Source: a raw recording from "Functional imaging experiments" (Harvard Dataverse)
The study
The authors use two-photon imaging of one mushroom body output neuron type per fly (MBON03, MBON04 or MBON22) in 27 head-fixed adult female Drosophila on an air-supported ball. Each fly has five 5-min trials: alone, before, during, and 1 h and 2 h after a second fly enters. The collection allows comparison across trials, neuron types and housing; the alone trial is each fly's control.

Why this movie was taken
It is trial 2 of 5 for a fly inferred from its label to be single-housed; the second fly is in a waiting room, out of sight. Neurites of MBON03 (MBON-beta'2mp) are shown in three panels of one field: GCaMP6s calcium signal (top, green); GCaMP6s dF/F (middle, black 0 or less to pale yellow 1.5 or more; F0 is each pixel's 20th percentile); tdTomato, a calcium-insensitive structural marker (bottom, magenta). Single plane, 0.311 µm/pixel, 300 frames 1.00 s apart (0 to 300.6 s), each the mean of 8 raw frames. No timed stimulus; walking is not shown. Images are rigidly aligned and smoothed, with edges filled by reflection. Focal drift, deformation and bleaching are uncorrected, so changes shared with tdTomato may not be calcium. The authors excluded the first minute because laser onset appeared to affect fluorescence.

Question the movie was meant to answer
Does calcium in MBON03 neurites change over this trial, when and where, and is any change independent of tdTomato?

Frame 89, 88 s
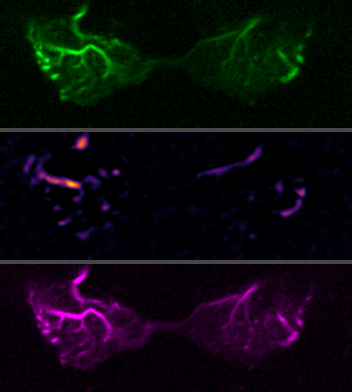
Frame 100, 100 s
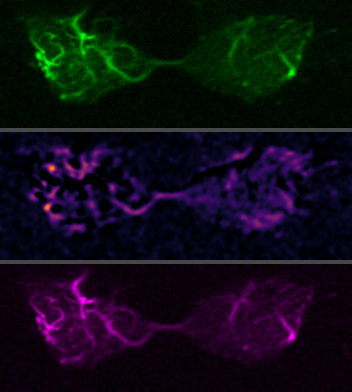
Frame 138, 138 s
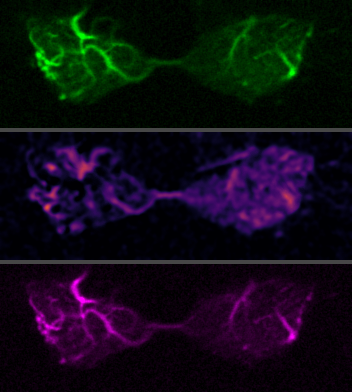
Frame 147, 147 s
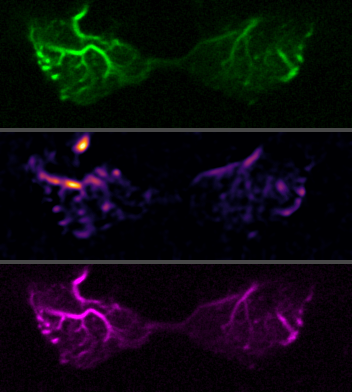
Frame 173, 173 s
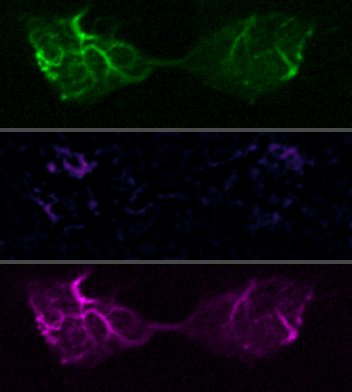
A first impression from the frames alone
MBON03 shows repeated spontaneous calcium bouts, with no timed stimulus and the second fly hidden. GCaMP6s repeatedly rises across both arbors within about 1-2 s and falls over several seconds. Onsets are near 65, 96, 113, 127, 149, 164, 174, 180, 195, 250, 265 and 293 s. In slice-matched comparisons (63 vs 73, 95 vs 96, 179 vs 181, 195 vs 214 s), GCaMP6s changes by roughly a fifth to a half while tdTomato changes by only a few percent. Late rises exclude bleaching, and bouts in both the thick-branch slice (119-120, 174 s) and the loop slice argue against focus as the cause. From other work, MBON03 pools beta'2 Kenyon cell input under dopamine control. Bouts without a delivered cue therefore suggest intermittent internal or movement-linked drive (inference). The notes report similar bouts in this fly's alone trial, so the hidden fly is not required.

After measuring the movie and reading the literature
Memory-output neuron fires in bouts without any cue
In one fly held under the microscope with no timed cue and no other fly in view, a memory-centre output neuron's calcium jumped 12 times in four minutes by about a fifth to two thirds, on both sides of the brain together, then faded over seconds to tens of seconds; what sets off the jumps was not tested.

The deciding tests for cause could not be run: no ball-speed trace, no GFP control and no second fly were available. What follows is one animal.

MBON03 is an output neuron of the fly's memory centre, one cell per hemisphere. The first reader saw its calcium rise repeatedly with no timed stimulus and the second fly hidden. The bouts are there. In fine neurites, after the first minute, GCaMP6s divided by the structural marker varies with an sd of 0.15 log units; the marker varies by 0.04. Twelve rises of 19-66% were detected, eleven at the reader's times. The clearest, frames 249 to 252, raises GCaMP6s 47% and tdTomato 7% in near-identical slices. Falls take about 4 to 47 s, and eight fast falls show that decay is not always slow.

Focus is the serious rival, since the brain moves. Between slice-matched frames 11 of 12 onsets still rise at least 5%, and over all five trials 43 of the 45 that could be matched do; arbitrary frames do so 16-27% of the time. A looser first version gave 39 of 50 and 8 of 12. Because onsets were picked by their rise, only survival of matching is independent evidence. One of the reader's four 'matched' pairs is not, and the after-2h movie is poorly separated from tdTomato (R2 0.53).

Could processing have made them? Averaging eight raw frames blurs timing to 1 s, so rise time and left-right lag are upper bounds. Smoothing and alignment act on both channels' images, so do not easily make a ratio change with a flat marker. Only a single plane is seen, and the per-pixel dF/F panel was not used.

All five trials show bouts, including the alone trial, so the second fly is not needed. Left and right rise together (r = 0.95), with the bridge (r = 0.94); neurites of the two cells may mix in each field.

The cause is open. Brain displacement accompanies 27 of 50 onsets against 12 expected, but in this movie only 6 of 12, and just 2 of 15 displacement peaks fall at an onset. Movement may therefore join many bouts without being necessary or sufficient. Kenyon-cell and dopamine drive were not tested.

Uncued activity tied to walking is known across the fly brain, and this neuron group is wake-promoting. The imaging of this neuron that I opened is odour-evoked. The source paper was not found. I judge it a new case of a known kind; aligning bouts with the archived treadmill data in every MBON03 fly is the next step.

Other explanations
1. Focus change between slices with different GCaMP/tdTomato balance. For: displacement at 27 of 50 onsets; tdTomato images explain 37% of main-movie ratio variance in-sample, and 53% held-out in after-2h, where G and R also correlate 0.95, so that movie is the least clean. Onset 245 in after-1h does not rise (x0.97). Against: 43 of 45 matched onsets, tdTomato nearly flat, ratio high for seconds after. About 5% as the whole cause.
2. Bleaching or laser onset. Against: rises to frame 285, 66% at 249. Under 1%.
3. Internal bouts without movement, about 35%. For: 23 of 50 onsets have no large displacement. Against: excess displacement at onsets.
4. Unlogged air flow, odour or light, about 8%. Bouts in the alone trial argue against the second fly only.
5. Calcium-independent GCaMP change such as pH, about 2%; untested.
Causes 3 and 4 compete with movement (55%); 1, 2 and 5 compete with real calcium.

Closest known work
Nearest: PMC10168698 (opened; Aimon 2023). Whole-brain activity rises with spontaneous walking bouts in all brain regions; it cites Siju 2020 and Zolin 2021 (not opened) for walking-linked mushroom-body dopamine neurons. Same: uncued activity bouts. Differs: it records behaviour; not MBON03 alone, and no claim of bilateral MBON03 bouts seen in the passages read. Left as new: uncued, slice-matched bouts in MBON03 on both sides, in one fly.
PMC4416108 (opened; Owald 2015): imaging of MBON-beta'2mp, but odour-evoked; searches for 'spontaneous' and 'basal' found no match.
PMC4273437 (opened; Aso 2014): one MBON-03 per hemisphere, arborizing in the contralateral beta'2mp; anatomy.
PMC4637407 (opened; Sitaraman 2015): this MBON group is wake-promoting and activated by beta'2/gamma5 dopamine neurons; uncued bouts not seen in passages read.
PMC4273436 (opened; Aso 2014): activating drivers with MBON-beta'2mp suppresses sleep.
PMC8354444 (opened): model; notes locomotion-related dopamine signals.
PMC7582864 (abstract): gamma-lobe and social attraction. PMC7606933 (abstract): bumblebee mushroom-body extrinsic neurons follow behavioural state.

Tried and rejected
Bleaching, saturation, duplicate frames. Focus as the whole cause. Frames 63 and 73 as slice-matched: C 0.904. A single decay time. A left-right lag: none at 1 s resolution, so shorter lags are untested. Pixel maps of the bouts: dominated by shifted branches in the 92-98 comparison. Displacement as a reliable marker of bouts: 2 of 15 peaks in the main movie. The strong combined p (0.000 of 4000 shuffles) is not relied on, because the per-event counts are modest.

